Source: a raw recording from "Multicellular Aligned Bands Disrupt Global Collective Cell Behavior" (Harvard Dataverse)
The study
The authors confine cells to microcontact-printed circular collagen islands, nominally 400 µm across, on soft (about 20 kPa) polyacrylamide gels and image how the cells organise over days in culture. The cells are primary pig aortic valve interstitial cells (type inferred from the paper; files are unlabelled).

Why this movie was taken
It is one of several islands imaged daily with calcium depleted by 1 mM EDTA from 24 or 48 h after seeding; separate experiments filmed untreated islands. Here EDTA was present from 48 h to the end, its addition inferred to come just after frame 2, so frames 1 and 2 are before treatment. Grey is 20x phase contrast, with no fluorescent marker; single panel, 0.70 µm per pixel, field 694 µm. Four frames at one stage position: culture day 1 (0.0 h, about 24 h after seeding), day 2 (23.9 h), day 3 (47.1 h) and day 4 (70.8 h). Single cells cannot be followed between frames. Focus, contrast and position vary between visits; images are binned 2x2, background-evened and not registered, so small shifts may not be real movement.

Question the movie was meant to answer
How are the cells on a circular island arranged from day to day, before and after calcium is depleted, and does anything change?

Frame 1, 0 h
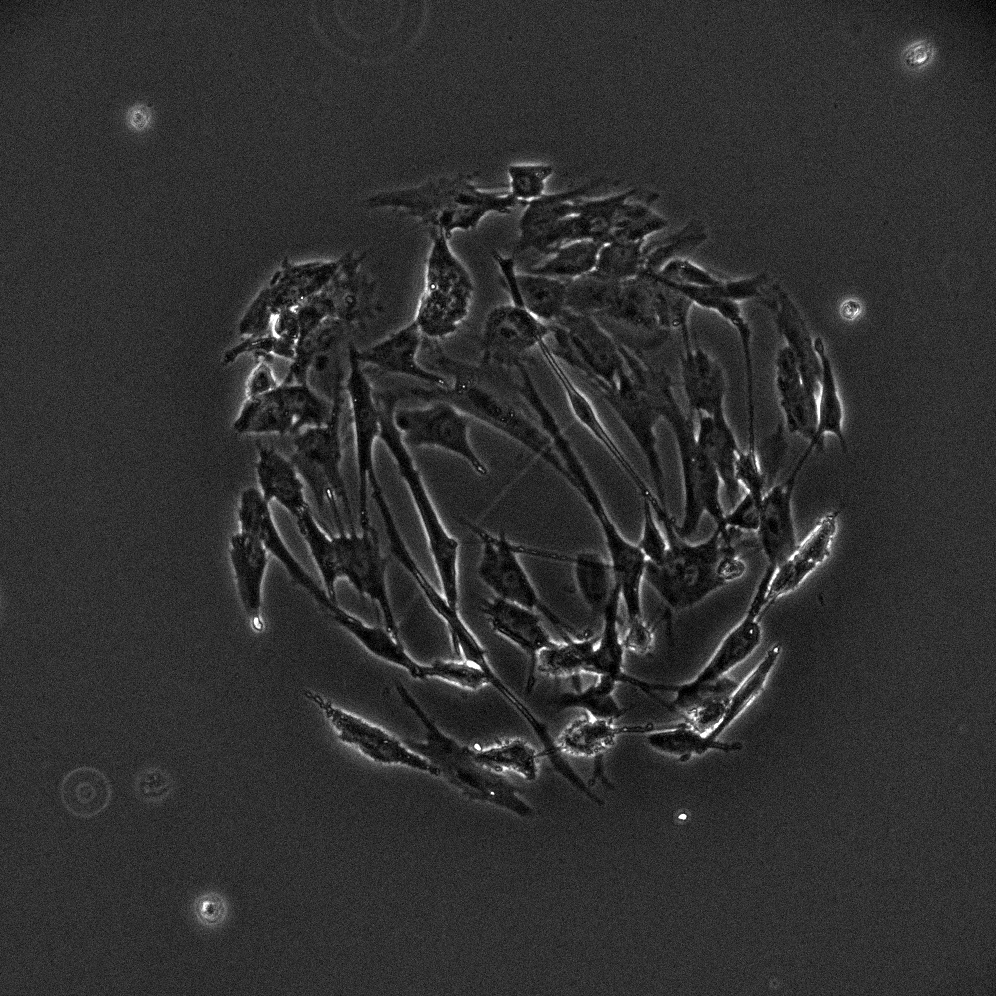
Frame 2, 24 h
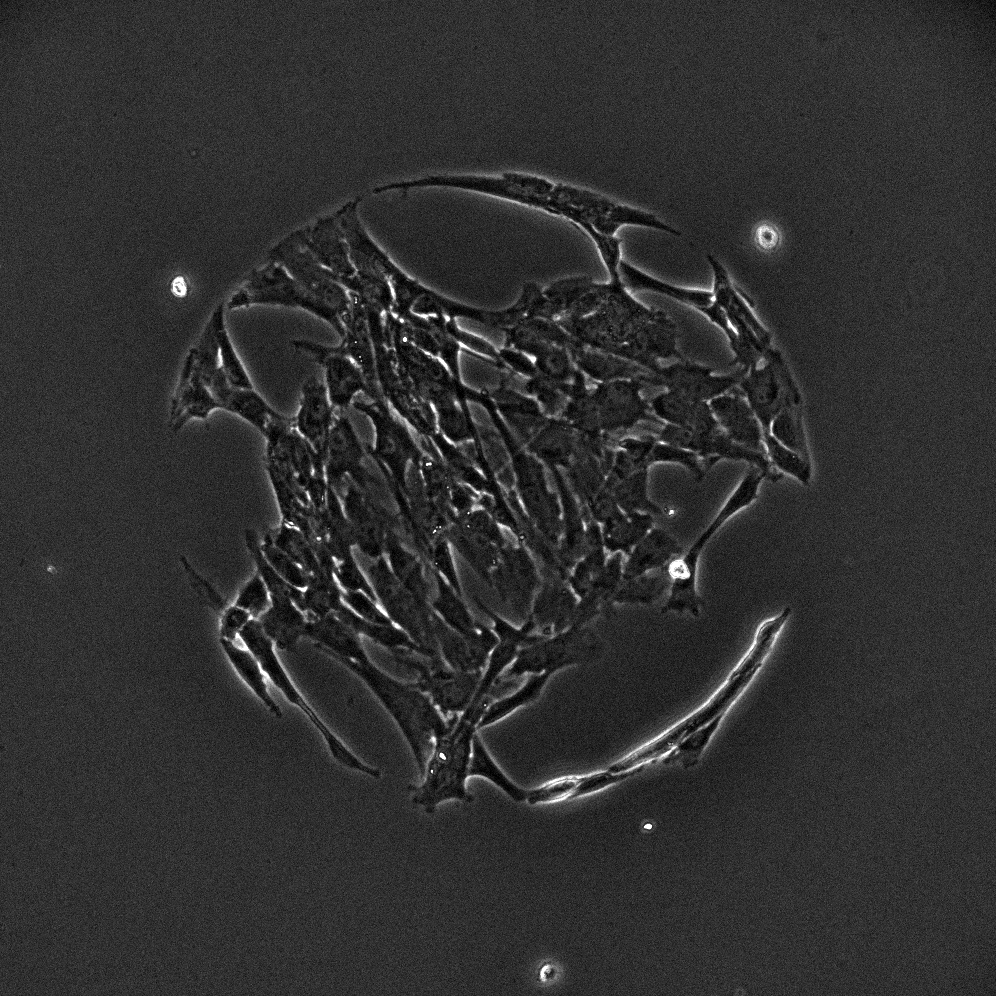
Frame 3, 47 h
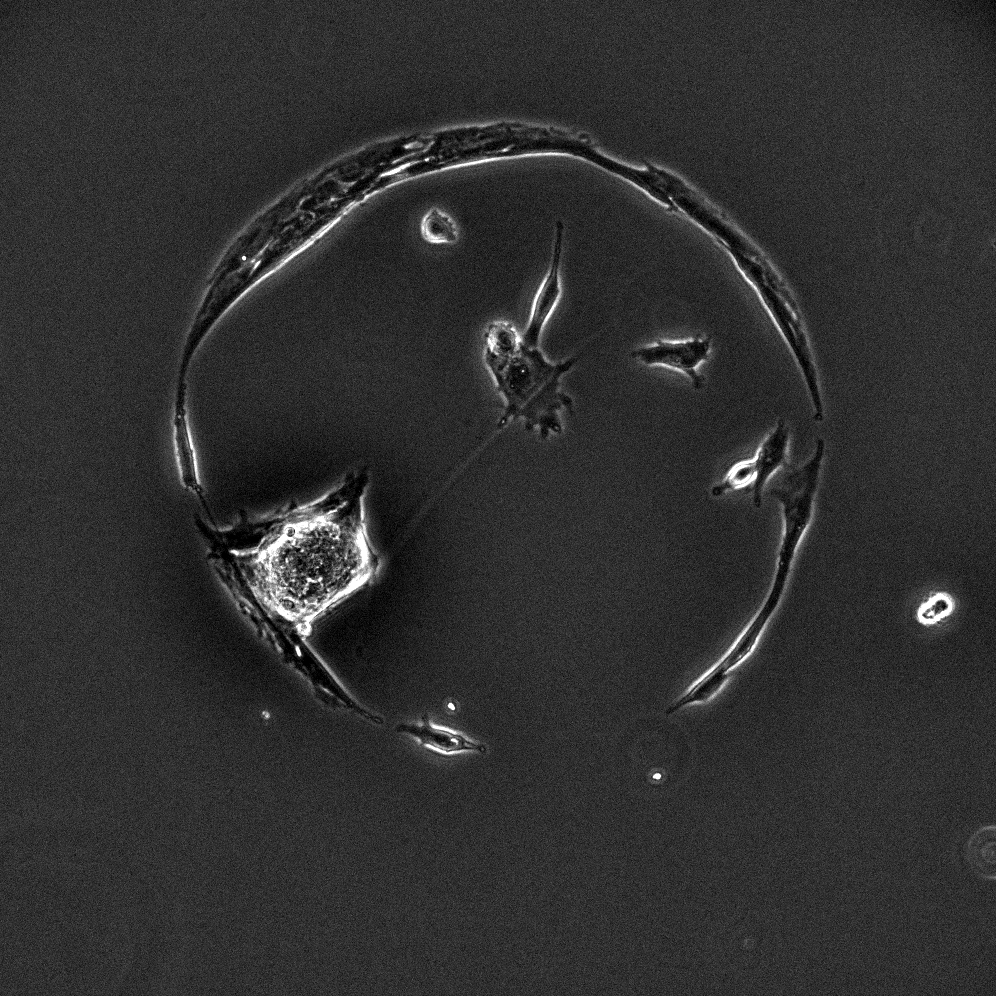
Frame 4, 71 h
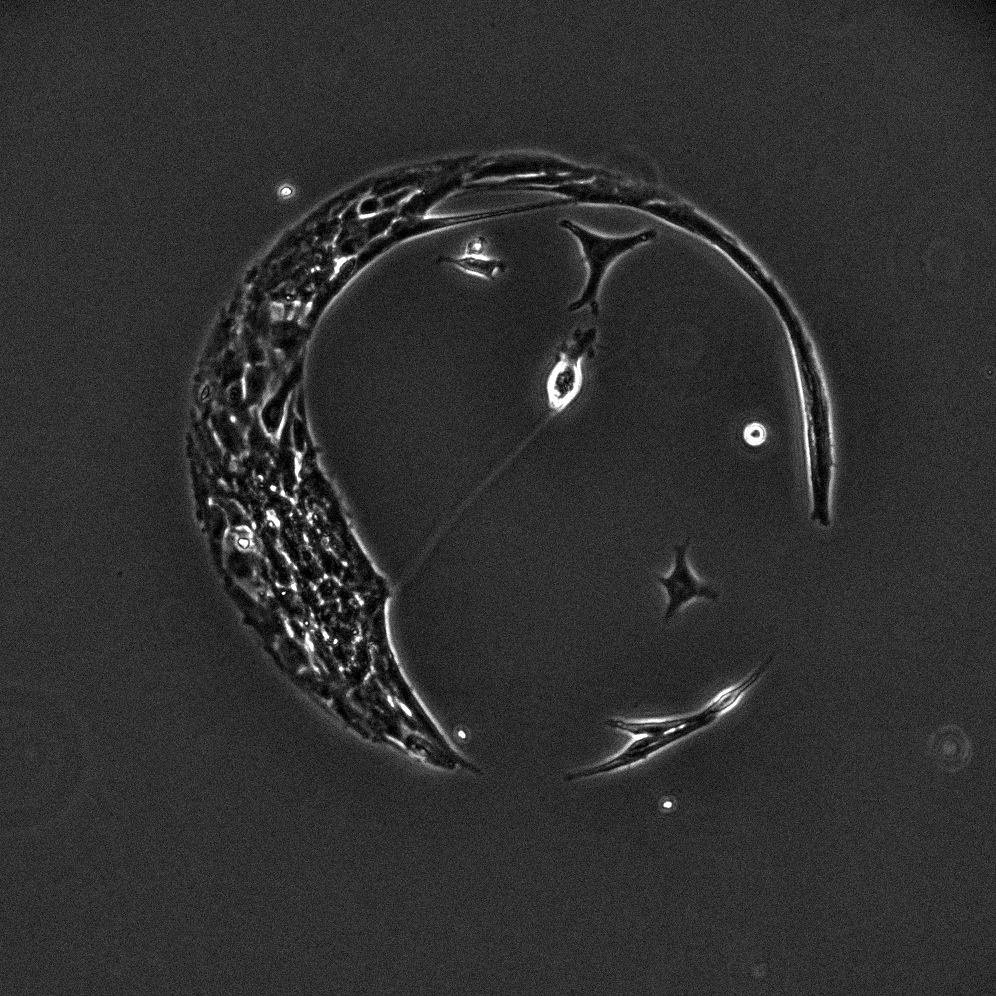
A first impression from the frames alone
A collapsed mound appears to respread into a cohesive crescent while EDTA is still present. At 47 h the lower left holds a compact, halo-bright mound. At 71 h flatter, packed cells cover about a quarter of the disc at the same place and are continuous with the upper rim band. If the crescent came from the mound, the tissue moved from contraction-dominated to adhesion-dominated without calcium being restored, so collapse is reversible. It resembles active dewetting followed by partial rewetting. Respreading is inferred from two daily frames. Inflow from rim bands and division are alternatives, since a mound this small may not hold enough cells for the whole crescent.

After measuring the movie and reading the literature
Collapsed valve-cell mound probably flattens into crescent
On one of six islands of pig valve cells, a compact mound seen one day was replaced the next by a flat packed crescent of cells in the same place, so the mound may have spread out again, though nobody watched it happen.

No test available here can show where the crescent's cells came from: there are two frames a day apart, no nuclei, no heights, no division marker and no untreated islands. What follows is one event on one of six islands.

The island carried a sheet already pulling away from parts of its rim at 24 h, before the inferred EDTA addition. By 47 h most of the disc was bare, with thin rim bands, a few single cells and a compact bright mound at lower left. By 71 h the mound had vanished and a flat, packed crescent lay in its place, running into the upper rim band.

Fixed marks register the days to about 3 um, so this is the same island. The images are single binned, background-evened frames with no projection or averaging across time. That processing exaggerates halo around the mound, which I avoided by outlining it by hand, but cannot create the change. The daily sampling does hide the route. The mound outline covered 6,837 um2. Lower-left cover grew from 15,845 to 33,187 um2, falling only in the mound's own sector and rising on both flanks, while the opposite rim showed no net loss. Those signs survived changes of registration, outline and circle centre.

This fits a mound flattening sideways, and a dome of plausible height could supply a 4-9 um layer (inference). Some measurements point the other way. The crescent covers 94% of the mound outline, but also over 80% of it when rotated by -15 to +30 degrees. Its widest part is about 22 degrees towards the upper band, and a third of the gain lies where that band already was. Packing barely differs at the mound angle. Inflow or flattening of thick rim bands is therefore a serious rival. I put the mound as main source at about 60%.

The switch from contraction to adhesion without calcium is untested. No force or free calcium was measured, and 1 mM EDTA may leave calcium in medium (established knowledge; medium not verified). None of five other EDTA islands formed a mound. One showed mild edge retraction and bridging.

The record does not mention the event, and the paper could not be read. The nearest paper opened, PMC11285874, treats spreading and de-wetting of aggregates on similar gels, with other cells and preformed aggregates. What is left as new is a possible collapse-and-return in valve cells on one island. Imaging every 15 min from 40 to 75 h with labelled nuclei, beside untreated islands, would settle it.

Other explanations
1. The crescent was built mainly by rim cells sliding in or by flattening of thick rim bands, with the mound lost or only partly incorporated. About 30%.
For: continuity with the upper band, widest point and much of the gain displaced towards it.
Against: the rest of the rim shows no net area loss (15,015 to 16,464 um2), and total cover rises from 36,025 to 53,201 um2. Band thickness is unknown, so area cannot exclude it.

2. Division as the main source, with the mound detached. About 7%.
Against: non-mound tissue in the sector would have to grow 3.7-fold in area in about 24 h, too much for division unless cells also spread. No division marker.

3. Imaging artefact (focus, halo, different island, splice). About 3%.
Against: dots and gel line persist to within a few pixels, and cells are sharp in both frames.

4. EDTA effect against spontaneous collapse and respreading of a poorly anchored sheet: cannot tell. Rim gaps precede EDTA, and 3 of 3 other 48 h EDTA islands stay largely covered. 1 mM EDTA may leave free calcium in medium containing about 1.8 mM (established knowledge; medium not verified).

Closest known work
Nearest paper opened: PMC11285874, S180 aggregates on micropatterned polyacrylamide. Same: cohesive cells on confined islands on compliant gel, in the wetting framework. It states that aggregates spread into a monolayer when cell-ECM tension is strong, that dispersed cells can de-wet into an aggregate when it is weak, and that blebbistatin can induce de-wetting. Different: preformed aggregates, another cell type, no EDTA, and in the passages I read no sheet-to-mound-to-sheet sequence. What is left as new: that sequence, if real, in valve interstitial cells, with a rim-following crescent, on one island.

PMC12442610 (opened), breast cancer spheroids flattening by active wetting. Same: a 3D mass becomes a cohesive sheet. Different: carcinoma, RAB5A-driven, unconfined.

PMC11908352 (not opened; search hits): control of active wetting in epithelial tissue.

Cited in PMC11285874, not opened: Douezan and Brochard-Wyart 2012 (dewetting of cellular monolayers), Beaune et al 2017 (reentrant wetting transition), Perez-Gonzalez et al 2019 (active wetting). Known here by title only.

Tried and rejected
A hull-based void measure failed because debris enlarged the hull and some islands were lost. A fixed-circle version missed two obvious holes in EDTA48h_A2_ROI10 frame 4 and part of the void in main frame 4, so its day 3 to day 4 falls are not used. The automatic frame 3 mask took in halo around the mound, so I replaced that part by hand polygons. A packing index by angle did not separate mound-derived from rim-derived cells. The gel line showed no clear deformation. Overlap of mound and crescent, tested by rotating the outline, was not specific. Literature searches gave no report of the same sequence.

